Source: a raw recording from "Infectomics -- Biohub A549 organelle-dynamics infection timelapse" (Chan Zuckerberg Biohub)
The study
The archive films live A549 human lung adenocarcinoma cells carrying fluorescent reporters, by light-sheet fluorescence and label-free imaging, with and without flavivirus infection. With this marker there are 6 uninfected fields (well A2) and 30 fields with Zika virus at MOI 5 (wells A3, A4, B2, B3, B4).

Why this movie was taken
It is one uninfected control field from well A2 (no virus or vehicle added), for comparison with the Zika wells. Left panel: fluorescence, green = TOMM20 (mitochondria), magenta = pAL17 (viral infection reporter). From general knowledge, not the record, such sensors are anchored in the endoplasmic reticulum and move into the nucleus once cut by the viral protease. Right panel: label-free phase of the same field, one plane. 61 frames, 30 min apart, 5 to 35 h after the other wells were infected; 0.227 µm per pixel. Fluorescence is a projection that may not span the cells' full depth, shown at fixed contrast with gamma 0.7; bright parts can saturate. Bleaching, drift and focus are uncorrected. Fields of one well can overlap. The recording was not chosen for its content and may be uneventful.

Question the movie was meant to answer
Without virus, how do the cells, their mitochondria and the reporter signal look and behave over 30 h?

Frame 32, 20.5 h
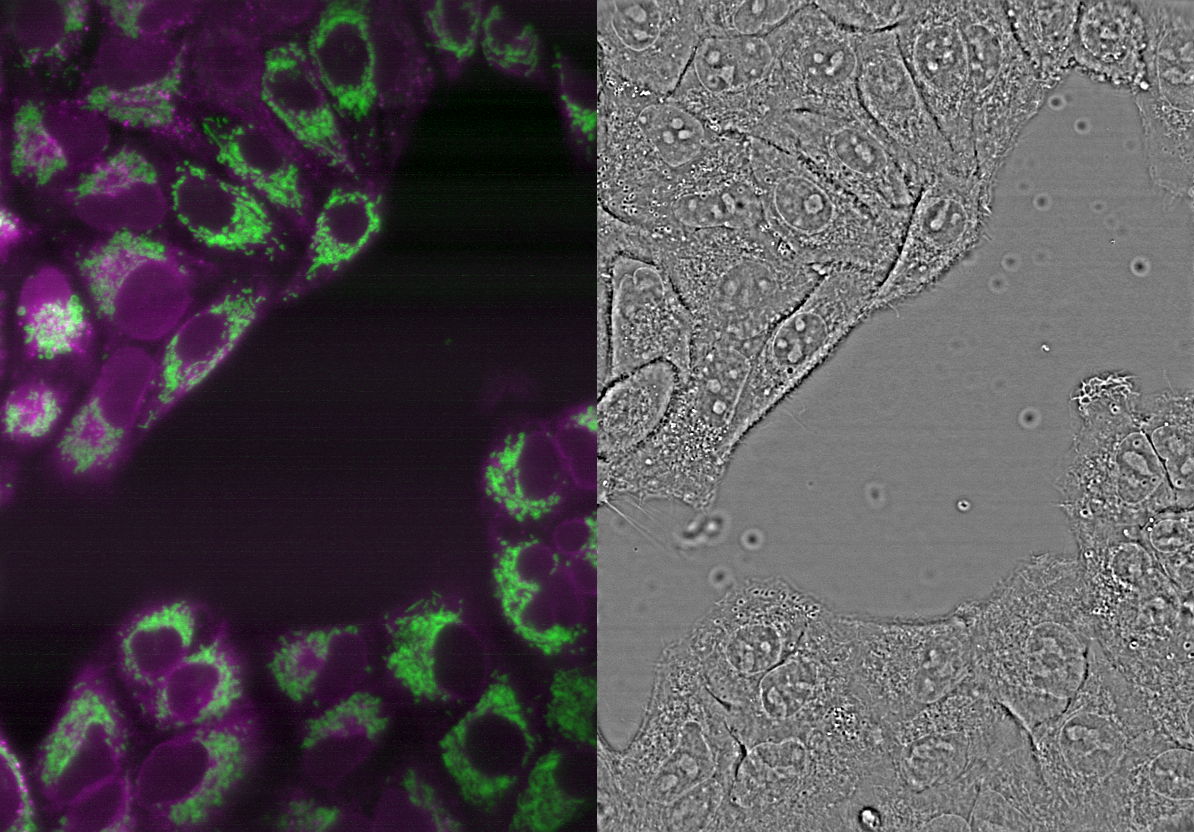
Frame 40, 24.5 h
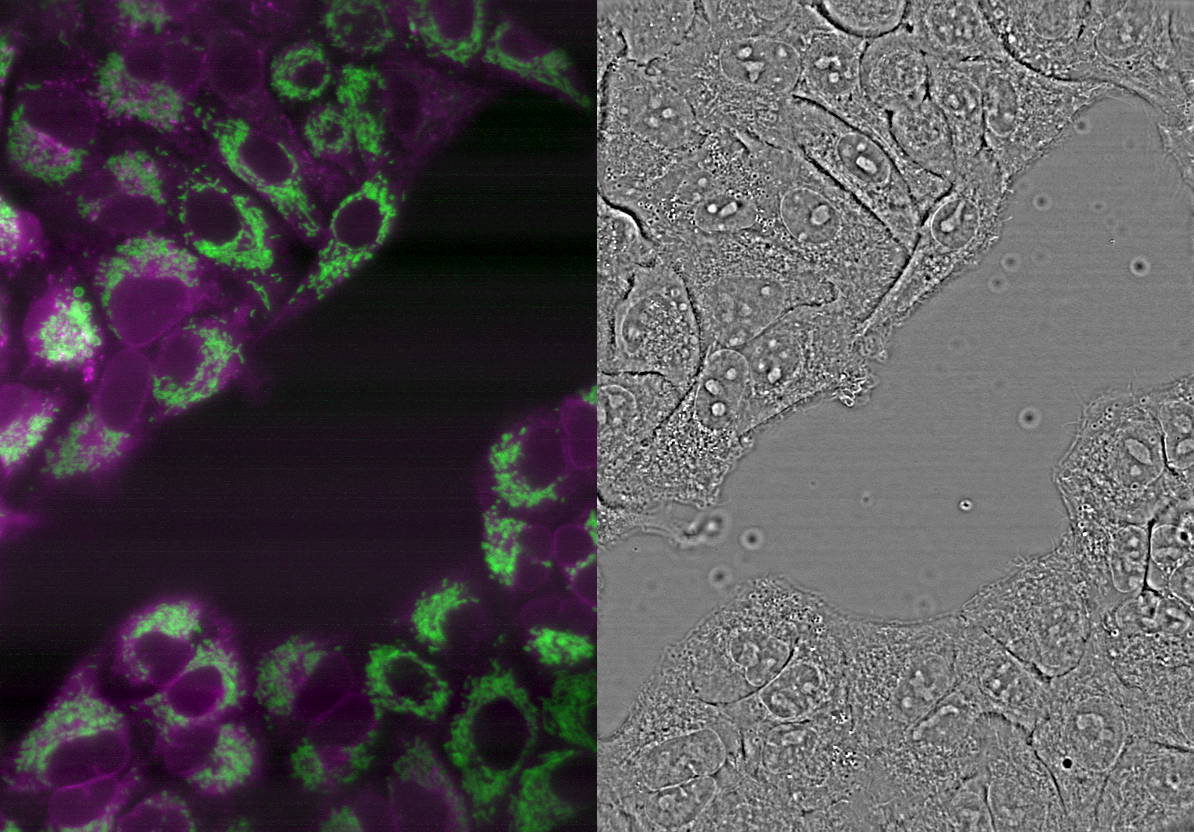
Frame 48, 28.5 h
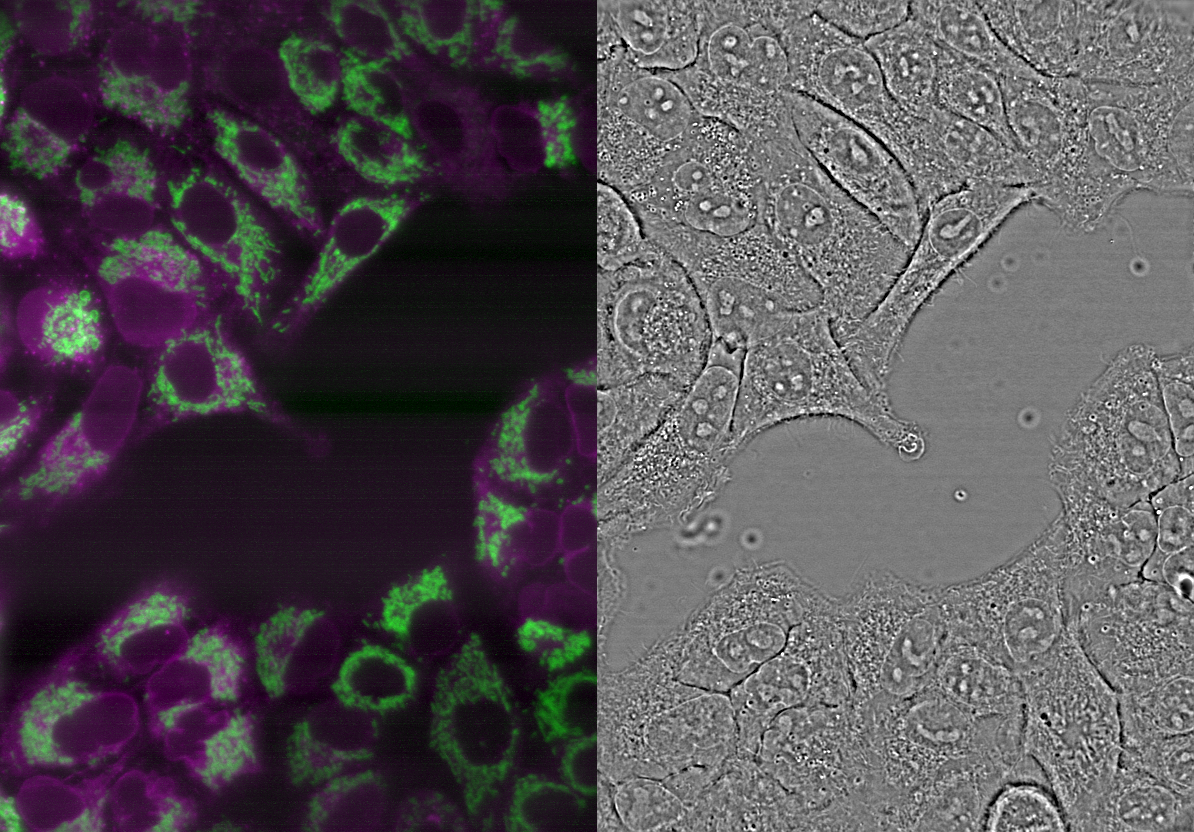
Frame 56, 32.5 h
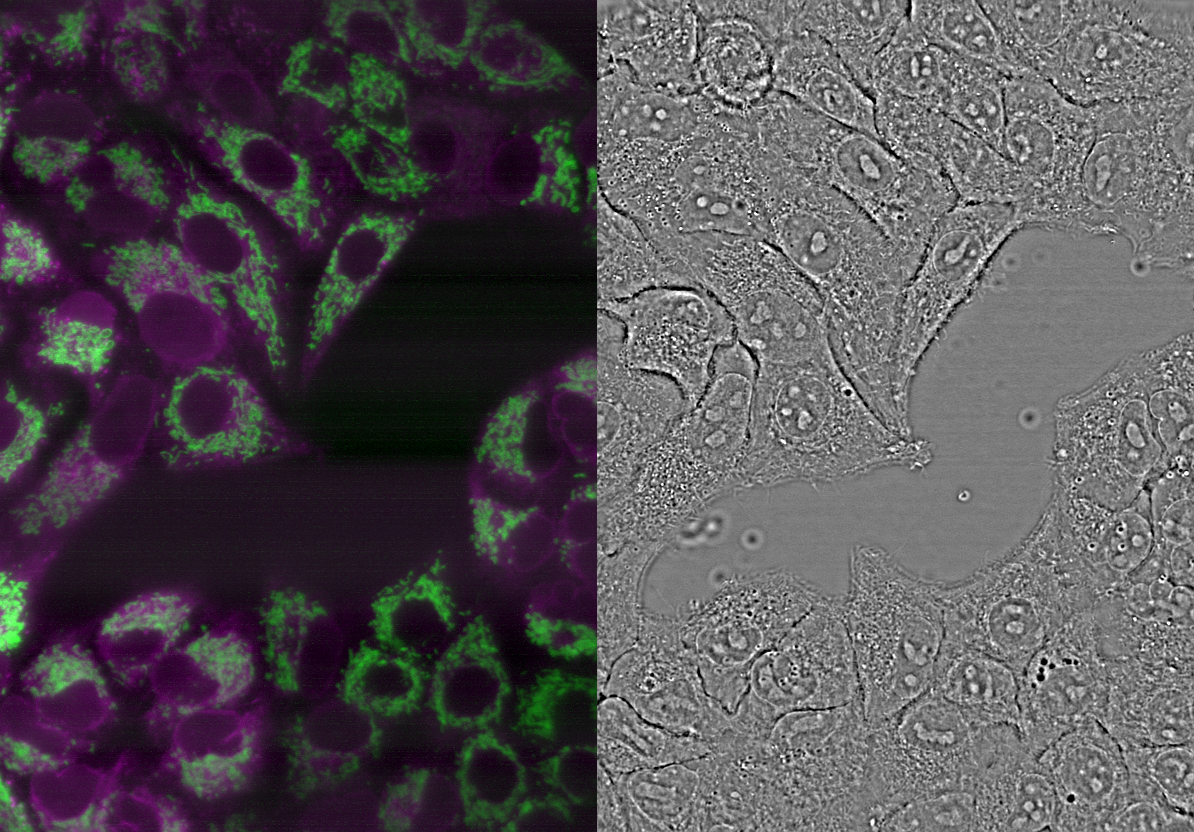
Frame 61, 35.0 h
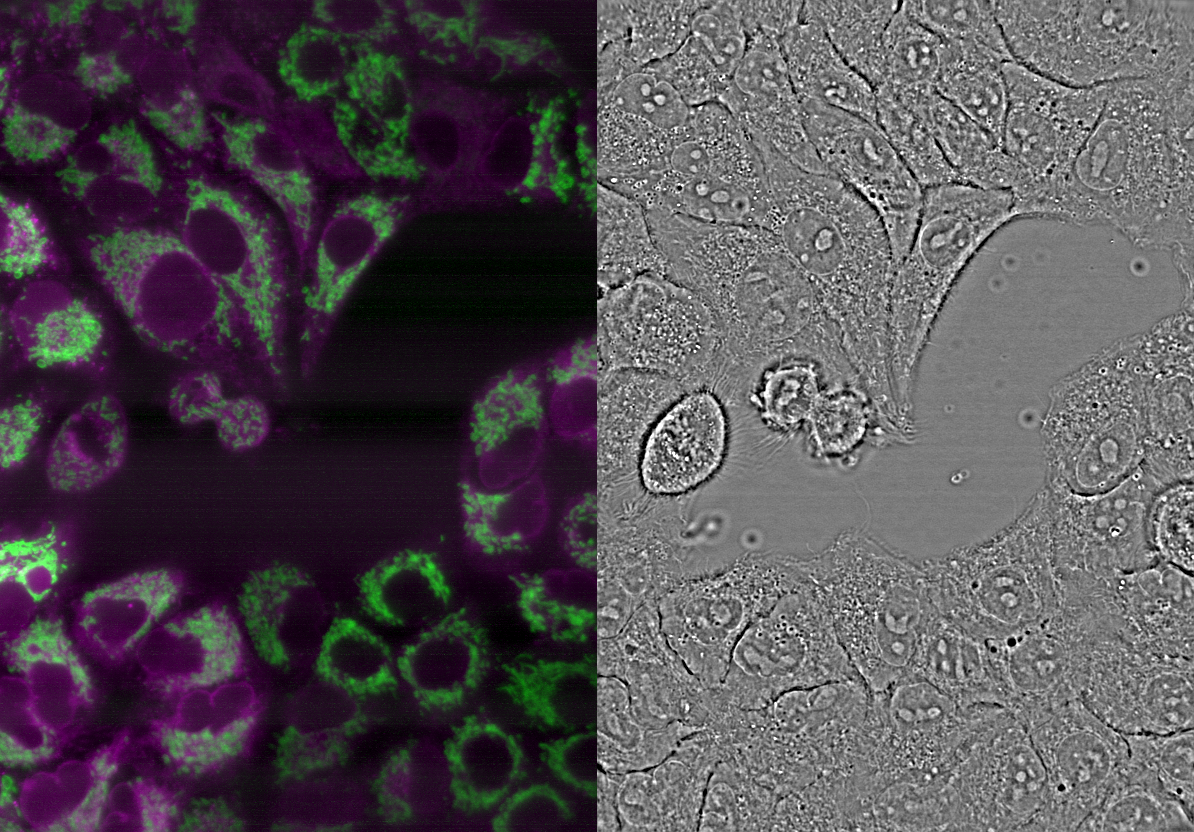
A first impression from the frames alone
A post-division cell keeps clumped and ring-shaped mitochondria for over 15 h, survives and partly loosens. Seen: after rounding at about 17.5 h this cell regains nuclear reporter but does not flatten. Its mitochondria form a dense clump with discrete small rings at the periphery (clear at 20.5 to 29.5 h), and bright reporter puncta sit beside the clump while neighbours have few. From about 31.5 to 35 h the clump looks broader and individual tubules are easier to resolve. Established: doughnut-shaped mitochondria are associated with oxidative or depolarising stress and can be reversible. Inference: this is a long-lasting, survivable stress state in an uninfected cell. It matters because perinuclear clumping could be scored as infection.

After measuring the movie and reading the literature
A surviving cell carries swollen, ring-like mitochondria for hours
One uninfected cell kept its mitochondria packed beside its nucleus for the last 16.5 hours of filming, with a few enlarged ones that look like hollow balls among normal threads; a similar body was already there before the cell divided, and the cell was alive when filming ended.

The tests that would decide a stress state (potential, superoxide, a matrix marker, volume imaging) cannot be run on these data. What follows concerns one cell in one movie.

The cell near the left border enters mitosis at 17.5 h, re-forms a nucleus within about an hour and stays compact to 35 h. Its mitochondria form one clump in 34 of 34 frames. Round, bright-rimmed bodies sit at the clump edge, some detached, in about 15 of 16 consecutive frames from 23.5 to 31 h. In 68 shuffled crops, 6 of 8 from this cell were clear circles against 0 of 50 from other uninfected cells, 2 of which were doubtful. Detection density was 2-3 times higher than elsewhere. Against this, an earlier detector showed no excess, the later one was tuned afterwards, I had already seen the target, and the hits come from one cell.

Three parts of the first reading change. The bodies are probably hollow or indented spheres rather than doughnuts: centres keep 63-82% of the rim signal, where a blur model matched to real tubules predicts about 9-31% for open doughnuts of 1.4-1.8 um and about 62-71% for spheres. The smallest bodies remain undecided. They are a minority among normal tubules. And one is plain in the mother at 16.5 h, so division did not start them.

Late loosening is slight: area rises about 10% and texture contrast slightly while the label dims and round bodies persist. Dimming could hide further expansion.

Compact clumps occur in all A2 fields opened, so clumping alone should not be scored as infection. In Zika field B3_0007 one cell is filled with similar bodies from 7 h, before its nuclear reporter brightens strongly. An uninfected cell having them shows they are not specific to infection; whether infection raises their number was not measured.

The nearest opened paper found that uncoupled mitochondria look like rings but are mostly indented spheroids (PMC5762872). Spherical mitochondria after oxidants precede apoptosis (PMC5320486). Here no drug was added and the cell survived filming. Oxidative stress, light, label load or ordinary variation could each be the cause. The record reports nothing of this.

Verdict: the bodies are real and long-lasting in this cell; swollen spheroids are the best reading; the recovery story is weak and the stress cause untested.

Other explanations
1) Open doughnuts: about 12%. Disfavoured for the bodies of 1.4 um and more, open for smaller ones. 2) Outer-membrane compartments from high TOMM20 load: about 10%. For: clump 1.5-1.7 times brighter than the rest of the field (0.51 vs 0.30 at frames 29-40; 0.41 vs 0.27 at the end). Against: one cell gives no dose relation; no matrix marker. 3) Normal tubules end-on or looped in a tall cell: about 8% for the isolated bodies. It does explain many small 'rings' in mesh, where detectors fire in ordinary cells. 4) Division as trigger: disfavoured by the mother's body at frame 24. 5) Infection: disfavoured by the uninfected well and no sustained nuclear reporter gain. 6) Phototoxicity: possible cause of swelling, untestable. 1-3 concern what the bodies are; 4-6 why they arise.

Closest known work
Nearest opened: PMC5762872 (passages). Within 10 min of CCCP most mitochondria look like rings; volume EM showed most lack a through hole and are indented spheroids. Same: ring look, partly filled centres expected. Differs: uncoupler, most mitochondria, minutes. PMC5320486 (passages): oxidants give spherical mitochondria that precede caspase-3 activation; rotenone gives doughnuts. Differs: drug-treated, leads to apoptosis. Not opened, abstracts only: PMC13278180 (outer-membrane compartments buffer protein load), PMC12162348 (galectin-8 gives perinuclear redistribution with doughnuts). Left as new: a minority of such bodies in one untreated reporter cell, present before division and for 16.5 h after, without death.

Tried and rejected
Detectors 1-3: the first missed the edge bodies; the second found 12 of 14 but fired throughout ordinary mesh; the third showed no target excess and its recall was not measured. A check returned nothing. Detector 4 is tuned after the fact, recall 5 of 7, and most of its hits in other cells are mesh gaps or loops by eye (a check crops). Sister cell not followed: off the border. No infection rate claimed: one Zika field.
Could display or projection create them? Saturation: no, 0-5% of pixels. Gamma: profiles were linearised first. Projection: it can make a sphere look like a ring and stack tubules into loops; it is unlikely to give detached closed circles with dark surroundings in frame after frame. Reduction in size limits the smallest bodies. The claim comes from the whole movie, not an excerpt, but the target was chosen because it looked unusual.

